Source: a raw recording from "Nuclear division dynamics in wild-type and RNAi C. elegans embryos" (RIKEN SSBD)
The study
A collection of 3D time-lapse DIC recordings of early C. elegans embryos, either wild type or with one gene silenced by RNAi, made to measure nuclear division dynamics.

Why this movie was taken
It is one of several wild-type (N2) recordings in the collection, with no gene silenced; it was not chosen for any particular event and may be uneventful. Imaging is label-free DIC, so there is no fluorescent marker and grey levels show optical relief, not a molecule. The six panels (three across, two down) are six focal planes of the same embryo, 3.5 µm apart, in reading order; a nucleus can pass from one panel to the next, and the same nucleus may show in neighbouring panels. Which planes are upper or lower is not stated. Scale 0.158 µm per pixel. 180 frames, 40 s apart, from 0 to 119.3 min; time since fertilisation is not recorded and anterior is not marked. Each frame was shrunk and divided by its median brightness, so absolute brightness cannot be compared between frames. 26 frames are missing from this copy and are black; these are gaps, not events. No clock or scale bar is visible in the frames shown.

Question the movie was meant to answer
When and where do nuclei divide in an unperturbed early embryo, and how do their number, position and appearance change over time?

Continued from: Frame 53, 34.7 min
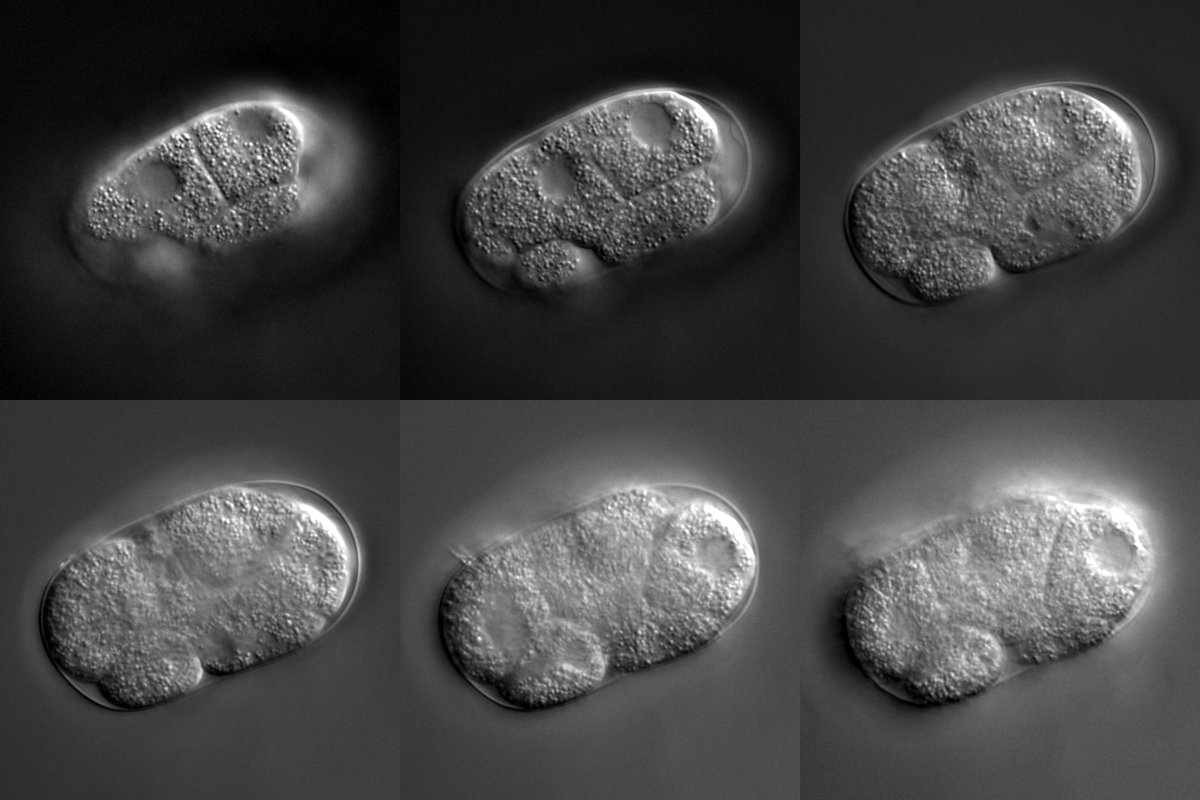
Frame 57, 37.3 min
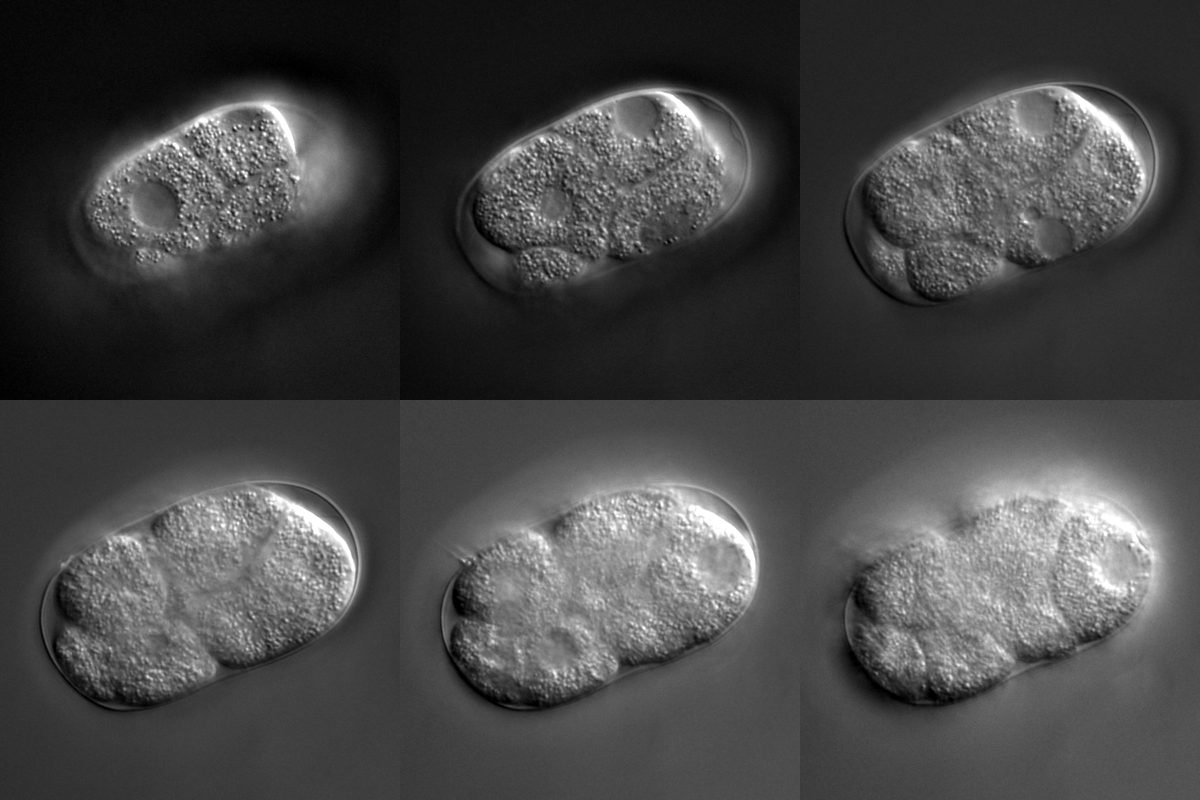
P2 has now divided, probably completing the eight-cell embryo with dorsal C and smaller ventral–posterior P3. Its clear zone stays elongated transversely in the fifth plane through 36.0 min, supporting the earlier reading of mitosis. A notch appears at the posterior pole by 36.7 and deepens by 37.3, roughly three minutes after EMS's furrow, so the germline precursor's lag has widened. In the sixth plane, a small cell now sits against E; this is probably P3. In other work, PAR-dependent polarity and spindle displacement make this division unequal and direct germline factors such as P granules into P3, which DIC cannot show here.

The older daughters are in interphase. MS's irregular clear patch becomes a round nucleus in the second and third planes, while E's nucleus remains outlined in the fifth. ABpr's nucleus enlarges in the first plane and ABar's moves deeper, so nuclear growth and repositioning are under way.

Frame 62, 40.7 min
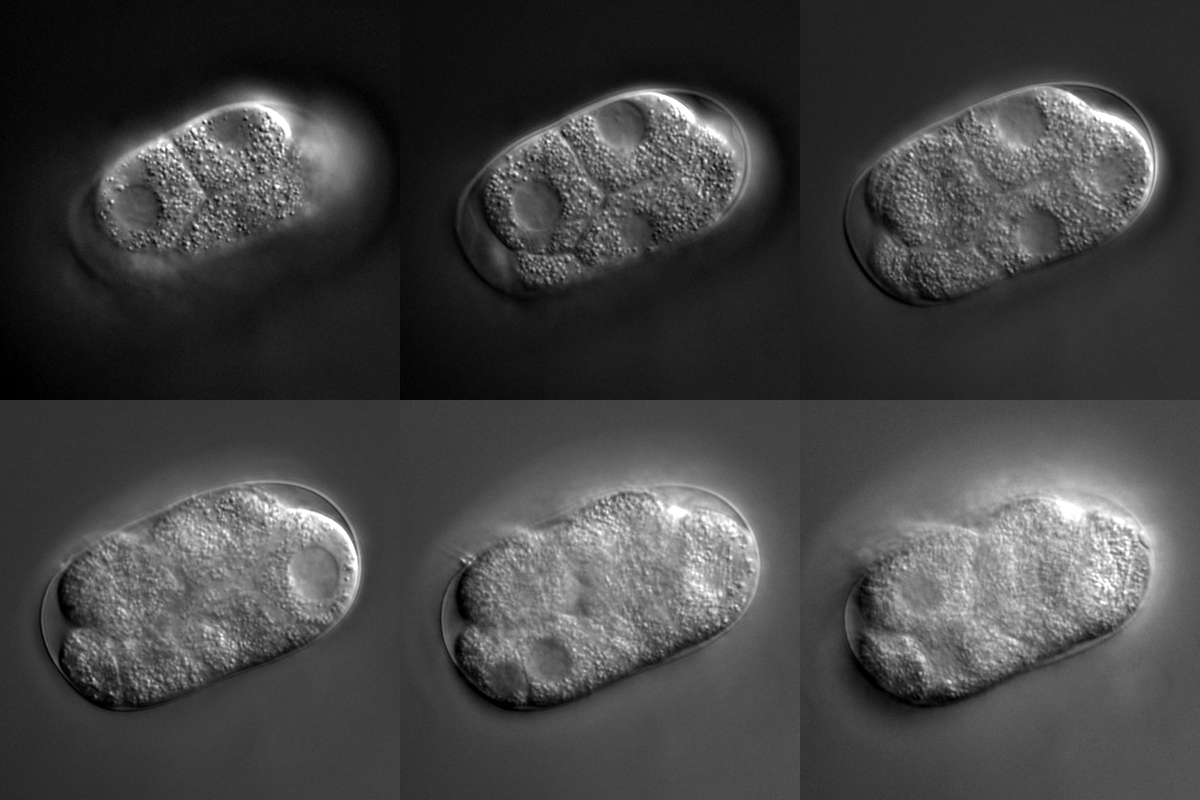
The embryo has settled into eight-cell interphase: older cells enlarge and reposition their nuclei, while P2's daughters complete division and rebuild theirs. P3 is now well supported, as a boundary separates a small posterior cell from E in the third plane by 38.0–38.7 min. By 40.7 a granule-poor zone lies beside E's nucleus in the fifth plane, probably P3's re-forming nucleus, and probable C has a rounded one in the sixth.

ABpr's nucleus swells and spans the first two planes, and ABar's extends through the first three, fitting continued nuclear import and envelope growth. ABal's nucleus travels from the fifth and sixth planes to the fourth, several micrometres deeper into its cell in about three minutes, probably pulled by microtubules on its centrosomes. ABpl's nucleus remains hard to resolve.

E flattens beneath ABpr and their cleft narrows, consistent with adhesive contacts spreading as mitotic rounding ends. None of the outlined nuclei has visibly broken down.

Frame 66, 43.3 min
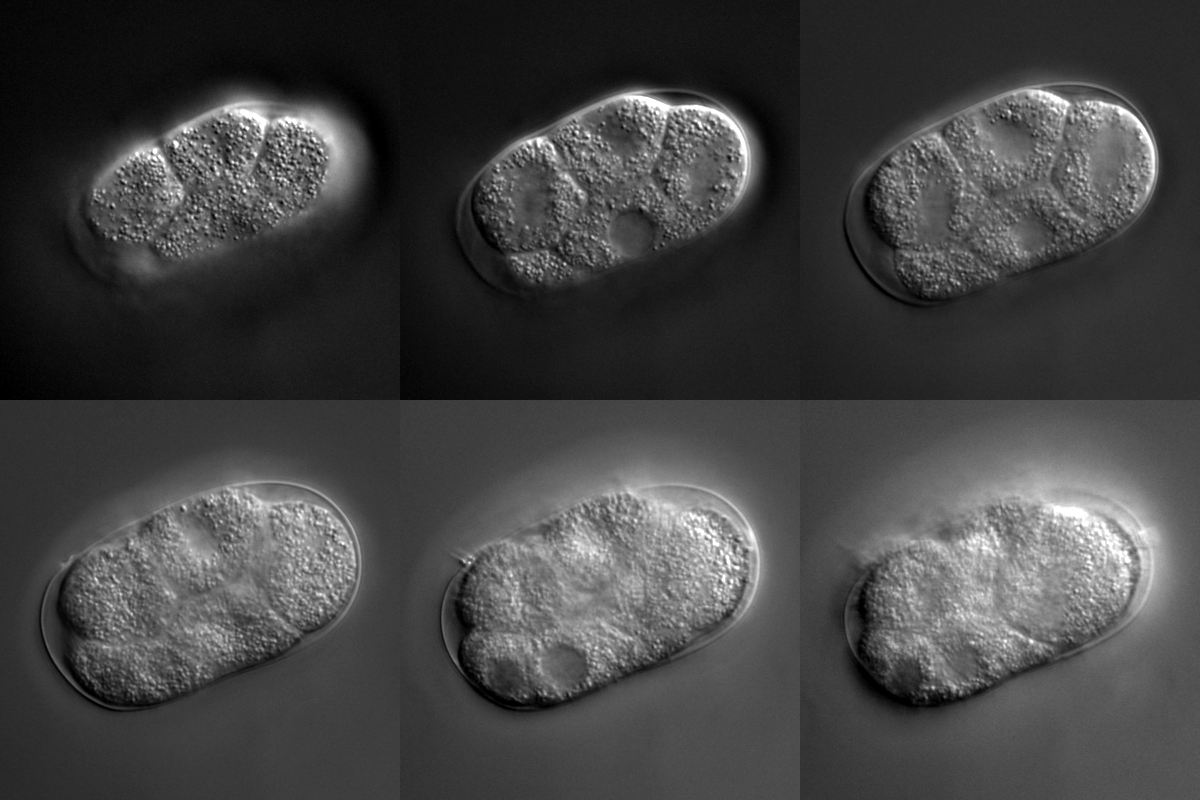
The AB granddaughters are entering mitosis as a near-synchronous group. ABpr and ABar have crisp nuclei at 41.3 min that lose definition between 42.0 and 43.3, and ABal's outlined nucleus becomes a diffuse, elongated clear zone, consistent with envelope breakdown and early spindle assembly. This comes about 14 min after their mothers' breakdown. ABpl remains hard to follow, though a large, rounded cell with a smooth centre, clearest in the sixth plane from 42.7, may be it. No AB cell has a furrow.

ABal also shifts across the embryo: its nucleus goes from the fourth plane into the second and third, while its cell body fills the anterior of the first plane. Mitotic rounding and pushing by neighbours, perhaps ABpl, could drive this. Clefts between AB cells sharpen as they round.

MS and E keep round nuclei, and P3's is now better defined in the fifth plane, so the lineage lag persists. C's is too faint to stage.

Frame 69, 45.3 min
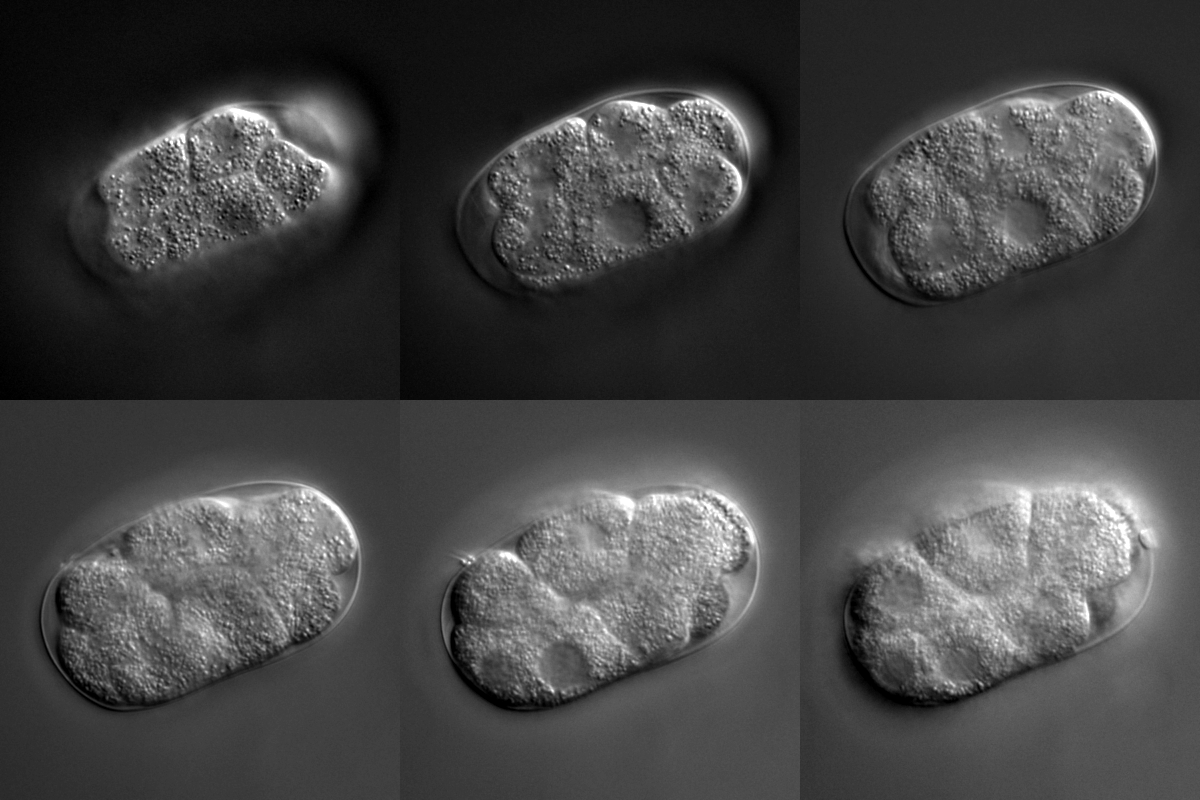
The AB granddaughters have gone from spindle assembly into anaphase and cytokinesis within two minutes, taking the embryo from eight cells toward twelve. In ABpr, the clear zone stretches dorsoventrally in the second plane through 44.0–44.7 min as the cell spreads ventrally over E; by 45.3 it has resolved into two patches, with a notch in the posterior surface between them. ABal indents anteriorly by 44.7 and is deeply cleft by 45.3. In the fifth and sixth planes the large anterior cell, probably ABpl, is also notched at its anterior surface from 44.7, which may be its furrow. The sharp dorsal boundary behind it already exists faintly at 44.0, so it is more likely a contact with ABar or an ABar daughter. ABar keeps a clear patch in its shallower planes but shows no unambiguous furrow. In other work, Wnt signalling turns its spindle by about 90° (PMC2814829), which might hide the division here.

MS and E still have round nuclei, and MS's now spans the second and third planes. C's nucleus is newly distinct in the sixth plane, so these slower lineages remain in interphase, or at latest prophase, as AB divides.

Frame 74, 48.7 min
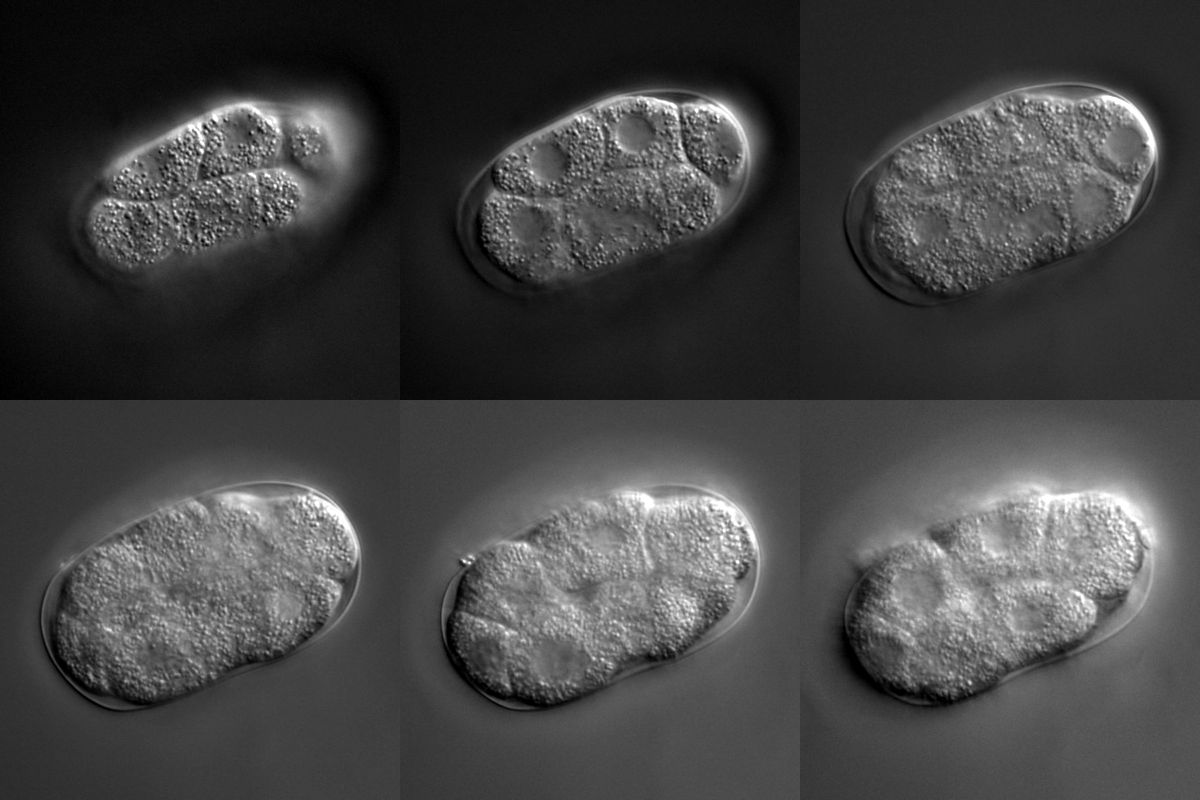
The AB lineage has returned to interphase while MS enters mitosis, so the embryo is now probably at twelve cells. ABpr's posterior notch deepens by 46.7 min and is a complete boundary by 48.0, with a clear nucleus re-forming in each daughter. Crisp nuclei also sit anteriorly in the third plane, probably in ABal's daughters, and dorsally in the second, probably in an ABar daughter, which supports the division I could not resolve earlier. ABpl's products remain less certain.

The cells press together and their clefts narrow, consistent with tension relaxing after mitosis.

MS's large nucleus softens by 48.0 and by 48.7 is an irregular, elongated clear zone, consistent with envelope breakdown and early spindle assembly about five minutes after the AB cells. E's nucleus is still outlined in the fifth plane, though softer, so it may be approaching breakdown. C's nucleus has enlarged in the sixth plane and P3 is separated by a sharper boundary in the fifth; neither shows mitosis, so the lineage order holds.

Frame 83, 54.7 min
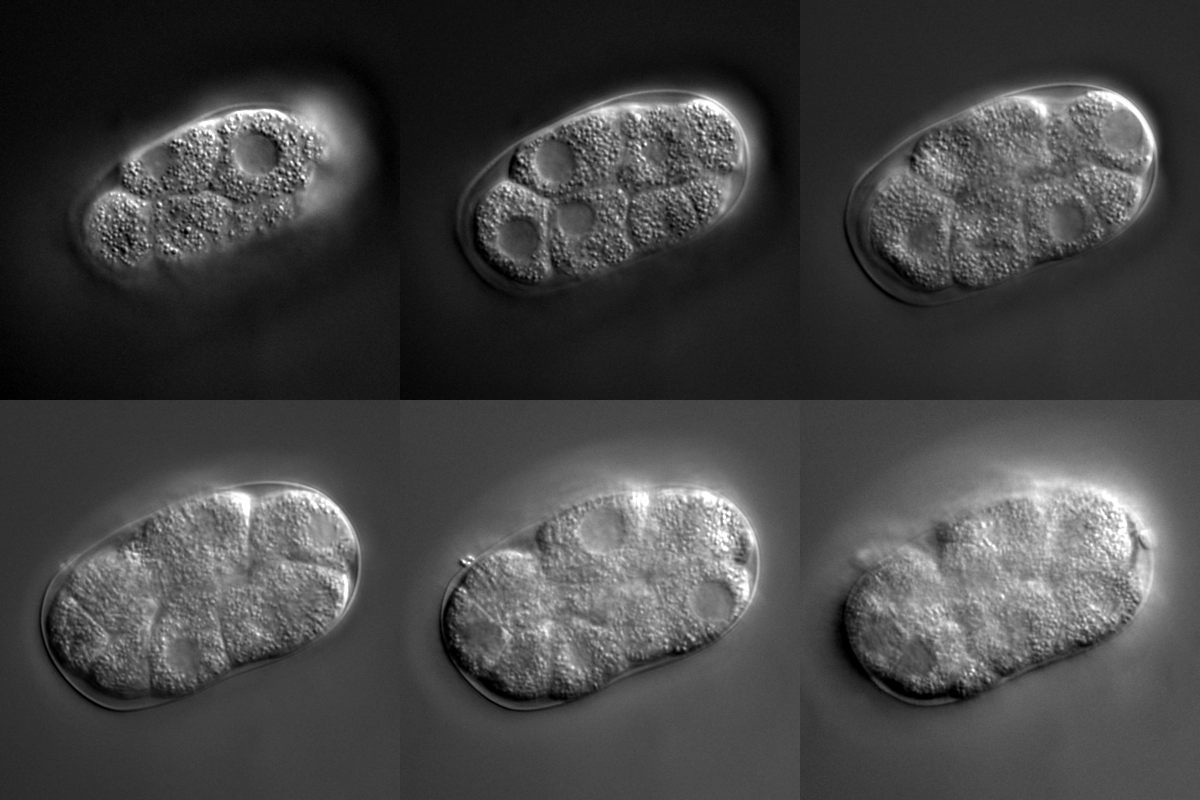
MS and then E have divided, taking the embryo to probably fourteen cells, and C has now entered mitosis. MS's spindle zone lay lengthwise at 48.7 min; its ventral cortex is notched by 49.3 and deeply cleft through most planes by 50.7. Nuclei re-form in MSp (second plane) and MSa (third) by 52.0 and are crisp by 53.3. In other work, Wnt-driven POP-1 asymmetry makes such anterior–posterior sisters differ.

E's nuclear outline is lost by 50.7. New clefts among the small ventral–posterior cells by 52.0, then a nucleus in the fourth plane, probably Ea's, suggest E divided one to two minutes after MS; Ep and P3 are hard to tell apart. C's large nucleus becomes a diffuse elongated zone at 52.0 and is gone by 53.3. A rounded bulge at C's site by 54.7 suggests cytokinesis, which I cannot confirm.

The AB nuclei stay intact and enlarge, so these cells remain in interphase, and the ventral clefts close as MS's daughters flatten against their neighbours.

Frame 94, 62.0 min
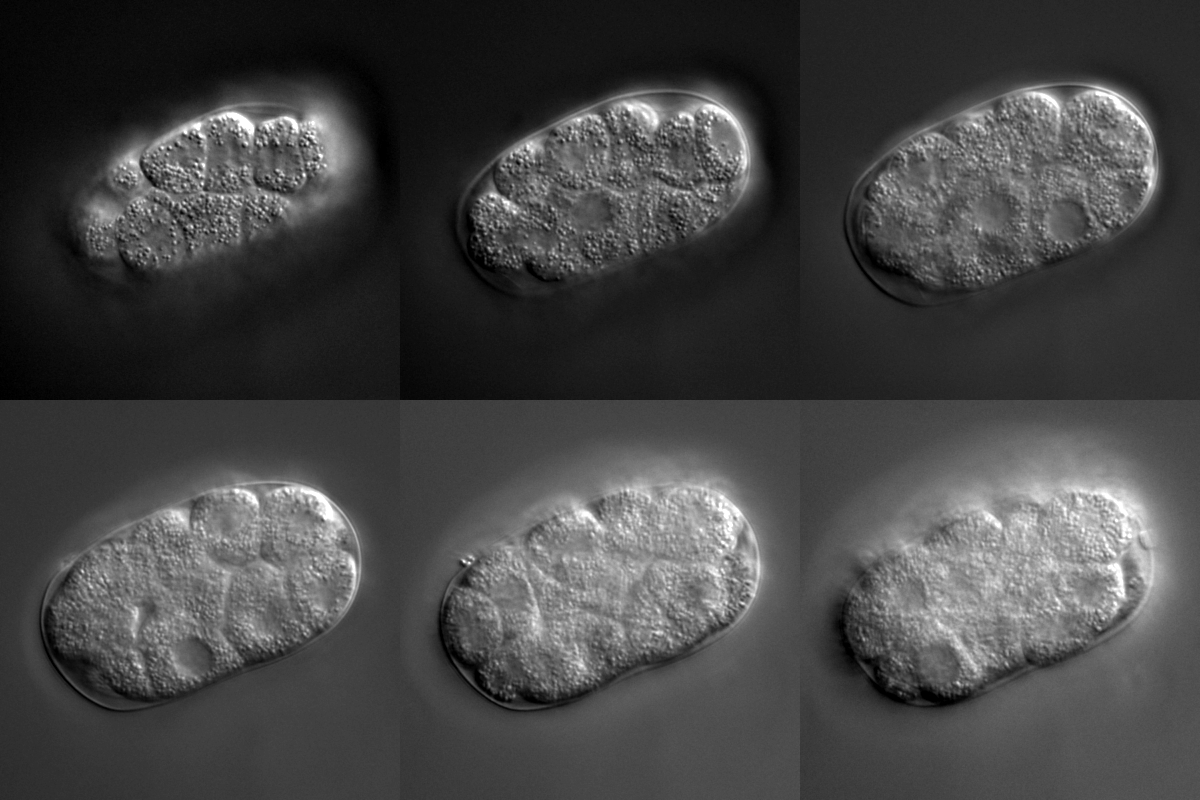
The AB lineage has passed through another mitosis: its eight cells are probably now about sixteen, bringing the embryo to roughly 24 cells. AB nuclei stay large and outlined, about 6–7 µm across, through 58.7 min, soften between 59.3 and 60.0, and are largely replaced by small or irregular clear zones by 62.0, when new clefts divide the dorsal cells and the former large posterior ABpr daughter. This breakdown comes about 17 min after the last AB round, against 14 before it, suggesting a lengthening cycle. I cannot count every furrow, especially in the deeper planes.

MSp and MSa keep round nuclei in the second and third planes, as does probable Ea in the fourth, so these slower lineages remain in interphase.

C's division is better supported: its site bulges strongly at 56.0 min, then a nucleus re-forms there by 57.3 in the sixth plane as the cleft closes.

P3 has probably divided too. Its nuclear outline in the fifth plane weakens at 58.7–60.0 min, and by 62.0 a small new cell sits at the posterior–ventral surface beside a larger one with a re-forming nucleus, as expected for P4 and D. The large nucleus next to them in the sixth plane is probably Ep's.

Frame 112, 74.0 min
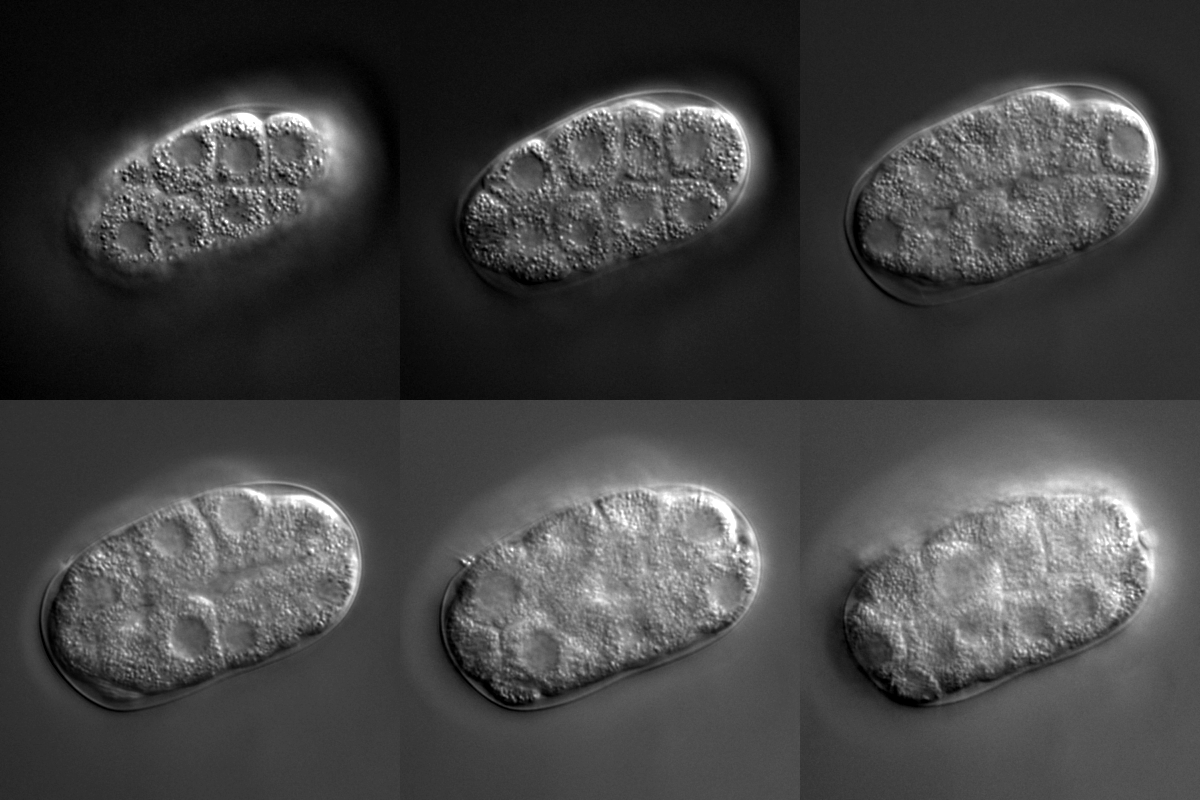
The embryo is now probably at about 26 cells: MS's daughters have divided while the AB cells rebuild their nuclei. MSp and MSa keep large, round nuclei through 66 min, MSa's until 68; both are gone by 70, and several smaller nuclei line the ventral side of the first two planes by 72–74, probably the four MS granddaughters. Breakdown comes about 20 min after MS's own, against roughly 17 for the last AB cycle, so the lineage lag widens.

AB nuclei are crisp and swollen along the dorsal and anterior sides by 74 min, supporting the inferred sixteen AB cells, all apparently in interphase.

Probable Ep's nucleus passes from the sixth plane into the fifth by about 66–68 min and stays outlined there, so Ep has moved in depth rather than divided. The small, sharply bounded cell beneath it, probably P4, persists at the posterior–ventral surface.

Probable Ea's nucleus also stays outlined and moves dorsally, farther from the ventral surface. In other work, Ea and Ep begin ingressing at the 26-cell stage by myosin-driven apical constriction (PMC10081768); this may be gastrulation starting, but internalisation is not visible yet.

